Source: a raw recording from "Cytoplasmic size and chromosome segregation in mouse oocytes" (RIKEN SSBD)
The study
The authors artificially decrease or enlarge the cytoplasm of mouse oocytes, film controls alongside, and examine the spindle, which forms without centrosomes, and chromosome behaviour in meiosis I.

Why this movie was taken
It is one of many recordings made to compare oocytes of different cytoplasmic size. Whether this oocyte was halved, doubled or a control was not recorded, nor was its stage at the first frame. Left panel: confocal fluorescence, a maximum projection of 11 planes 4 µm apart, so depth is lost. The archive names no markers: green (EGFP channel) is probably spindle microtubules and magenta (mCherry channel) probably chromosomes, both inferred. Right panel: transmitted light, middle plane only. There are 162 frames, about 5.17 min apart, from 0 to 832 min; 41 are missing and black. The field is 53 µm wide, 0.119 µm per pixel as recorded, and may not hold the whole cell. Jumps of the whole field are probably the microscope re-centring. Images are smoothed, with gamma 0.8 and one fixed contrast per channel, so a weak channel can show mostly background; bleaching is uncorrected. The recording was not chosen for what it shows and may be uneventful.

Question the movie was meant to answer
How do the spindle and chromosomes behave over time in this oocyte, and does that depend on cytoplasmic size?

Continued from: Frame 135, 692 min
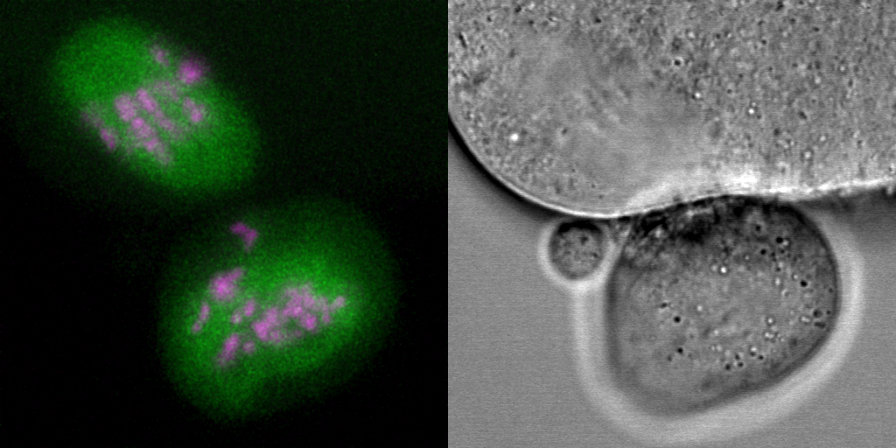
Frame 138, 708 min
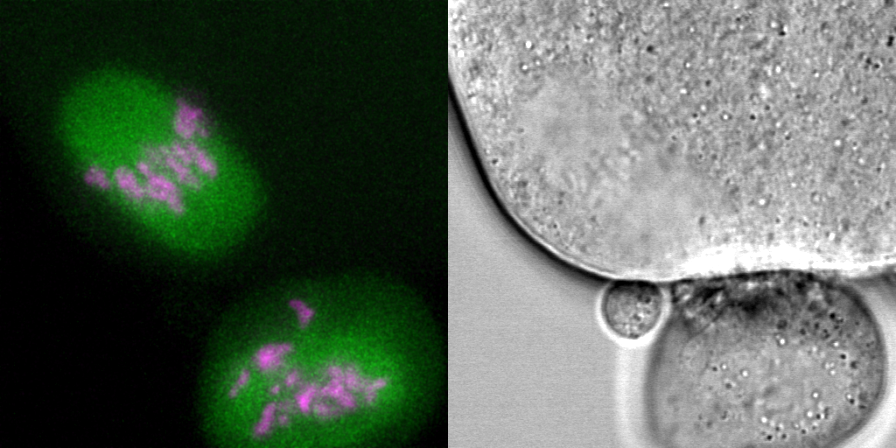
The oocyte's meiosis II spindle is drawing its chromosomes only slightly closer to a plate while its overall size stays balanced. It remains about 27 × 15 µm, and the main chromosome band, about 8.5 µm deep at 698 min, measures about 8 µm by 708 min; the parallel rods of 698 min look shorter and more crowded. Sister kinetochores are probably evening out opposing pulls, with no sister separation. Bodies still lie at both edges of the band, so the whole set spans about 10 µm, and the bright and faint ones have merged in projection. Alignment is incomplete.

The spindle also shifts about 5–6 µm sideways relative to the polar body, mostly after 698 min, bringing one flank slightly nearer the curved cortex. Actin-driven flow could move it there, but the oocyte turning beneath the polar body is equally plausible.

In the polar body, the chromosomes look like a continuous bar with a faint remnant at 698 min, then recover their 692 min pattern. This reversal supports a depth effect and indicates no lasting rearrangement. Its diffuse microtubules still form no poles.

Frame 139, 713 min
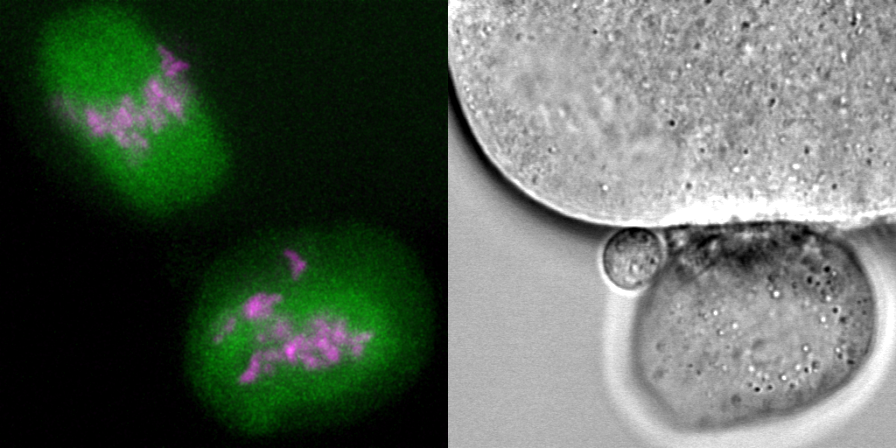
The oocyte's bipolar meiosis II spindle is turning without changing size, and its chromosomes draw into their narrowest band so far without settling into a clean metaphase II plate. It stays about 28 × 15 µm, but its long axis swings roughly 10° and now points more steeply toward the division site. Relative to the polar body it also moves about 2 µm further in the direction seen at 708 min. Both could come from uneven cortical actin flow or from the oocyte continuing to turn on the polar body; I cannot follow enough granules to decide.

The main chromosome band narrows from about 8 to 6–7 µm along the axis. Balanced kinetochore pulling could tighten it, but its individual rods are also less distinct, so turning in depth may contribute. A bright body still projects from one edge, and the one at the other edge has dimmed, probably by moving in depth. No sister sets have separated.

The polar body's chromosomes keep their arrangement within diffuse, pole-less microtubules, which suggests no strong directed forces act there.

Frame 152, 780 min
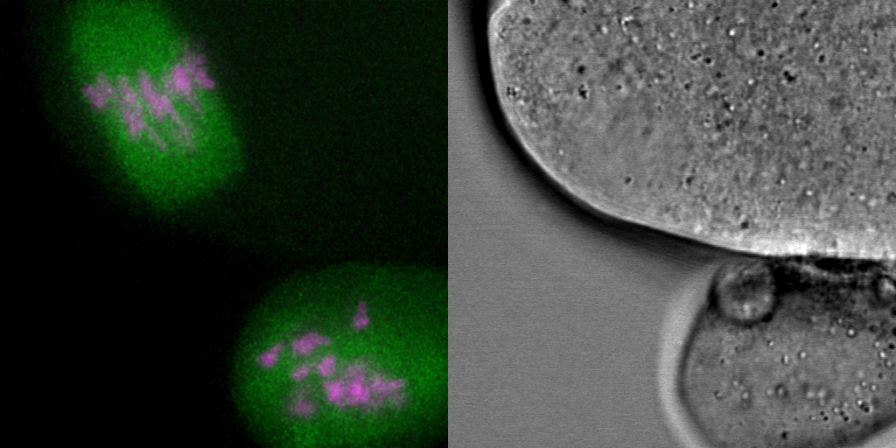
The oocyte's meiosis II spindle stays bipolar but still does not hold a tight plate, so the narrowing I described at 708–713 min was temporary. Its chromosomes already span about 10–11 µm of the axis at 718 min, form oblique rods by 734 min, occupy about 11–12 µm at 770 min, and draw in only slightly by 780 min. The rods lie parallel to the axis, probably because kinetochores attached to opposite poles pull on sisters that centromeric cohesion still holds. No anaphase separation appears. Spindle width stays near 15 µm; one pole has left the field, so its length is unknown.

The spindle hugs the cortex while its chromosomes move from about 33 to 41 µm from those of the polar body by 734 min, then hold near 40 µm. The oocyte or polar body turning, or spindle sliding along cortical actin, could explain this. A small round fragment without detectable chromosomes also comes to overlap the polar body's edge, favouring turning.

The polar body's chromosomes separate into more discrete condensed bodies within diffuse, pole-less microtubules, with no sign of a nucleus re-forming.

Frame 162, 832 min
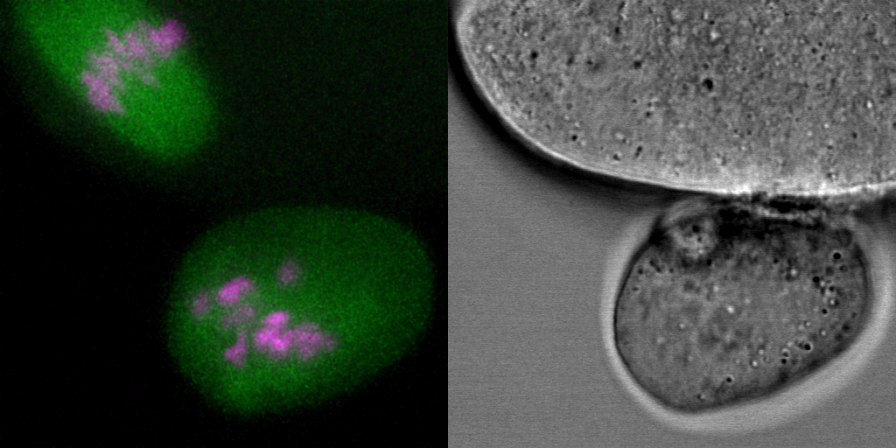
The oocyte ends the recording in a metaphase II-like state: its chromosomes are congressing again and no sisters have separated. The spread of axis-aligned rods, about 10 µm deep at 780 min and still loose at 806 min, draws into a ragged band roughly 7 µm deep by 822–832 min. Balanced kinetochore pulling, with cohesion holding sisters together, probably drives this. A bright body stays at the spindle's flank, and earlier tightening reversed, so stable alignment is unproven. Mouse oocytes normally hold this stage through Emi2 inhibition of APC/C until fertilization.

The spindle, still about 15 µm wide, turns roughly 15–20° to lie more nearly parallel to the nearby cortex, as is typical of metaphase II. Its chromosomes come about 4 µm closer to those of the polar body, mostly between 806 and 822 min, so their separation was partly reversible.

The polar body, about 32 × 25 µm, keeps condensed chromosomes without spindle poles. Without a known size class, none of this can be attributed to cytoplasmic volume.

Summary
A mouse oocyte builds its spindle without centrosomes, mainly through chromatin-driven nucleation, organizing centres and motor sorting. It completes meiosis I and builds a meiosis II spindle without rebuilding a nucleus in between. Markers and molecular causes are inferred here. The germinal vesicle, intact at 67 min, had gone by 83 min. The spindle elongated by 114 min and overextended to about 50 µm at 150–155 min, scattering its bivalents. It shrank to a stubby mass about 30 µm long at 238 min, then re-extended into a thick barrel of about 41 µm by 263 min. Most bivalents formed a ragged plate by 362 min, but outliers persisted to 475 min. Anaphase I began between 475 and 491 min, with the sets already about 28 µm apart at 491 min. The polar body formed, and the midzone bridge faded mostly between 568 and 589 min. The oocyte's condensed chromosomes then nucleated a new ball, which became bipolar between 636 and 672 min. The chromosomes tightened, loosened and regathered, ending in a metaphase II-like state at 832 min. The polar body kept condensed chromosomes but formed no spindle poles.

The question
Partly. The movie shows behaviour over time: early elongation with scattered bivalents (114–171 min), contraction and re-extension (171–263 min), slow and reversible congression (284–475 min), separation into two sets (475–501 min), and meiosis II spindle assembly (589–687 min). It misses anaphase onset itself, and chromosome crowding prevents checking whether segregation was equal.

Dependence on cytoplasmic size is not answered. This is one oocyte of unrecorded class, and its full outline is never in view. Circles fitted to the visible cortex before anaphase suggest roughly 65–78 µm across, overlapping the 70–80 µm reported for mouse oocytes (PMC4728387). They cover only about a quarter of the outline and the plane may miss the equator, so they do not settle its class. In three other oocytes of the dataset, also of unrecorded class, two reached only about 35–37 µm of spindle length in early meiosis I and one stayed a ball about 20 µm across for some four hours. The long spindle and incomplete plate could therefore reflect cytoplasm, imaging stress, reporter expression or ordinary variation.

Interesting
1. The spindle elongated to about 50 µm before its bivalents congressed, shrank to about 30 µm while broadening, then re-extended (114–263 min). Outward sliding may have outrun kinetochore attachment. I am confident of the elongation, but less so of the contraction's size because the spindle also turned and tilt could contribute. Three-dimensional length measurements with graded kinesin-5 or HSET inhibition would test this.

2. Bivalents still spread about 18 µm along the spindle at 475 min, one outside its flank, yet the sets were apart 16 min later. The three other oocytes had more compact chromosomes before anaphase. The checkpoint may have tolerated misalignment, as known for rare misaligned bivalents (PMC3898714); late alignment is possible but had little time, so confidence is moderate. Faster imaging with kinetochore and Mad2 markers, then chromosome counts, would test it.

3. After sharing one midzone, the oocyte built a bipolar spindle while the polar body, about 27 µm wide and with condensed chromosomes, did not (589–832 min). In another oocyte of the dataset, a polar body about 26 µm wide did form a bipolar spindle, so neither its size nor being a polar body rules this out. This polar body may have inherited too few assembly factors or have lower CDK1 activity. I am confident of the difference, not the cause. CDK1 and Ran sensors, or factors injected into the polar body, could distinguish these.

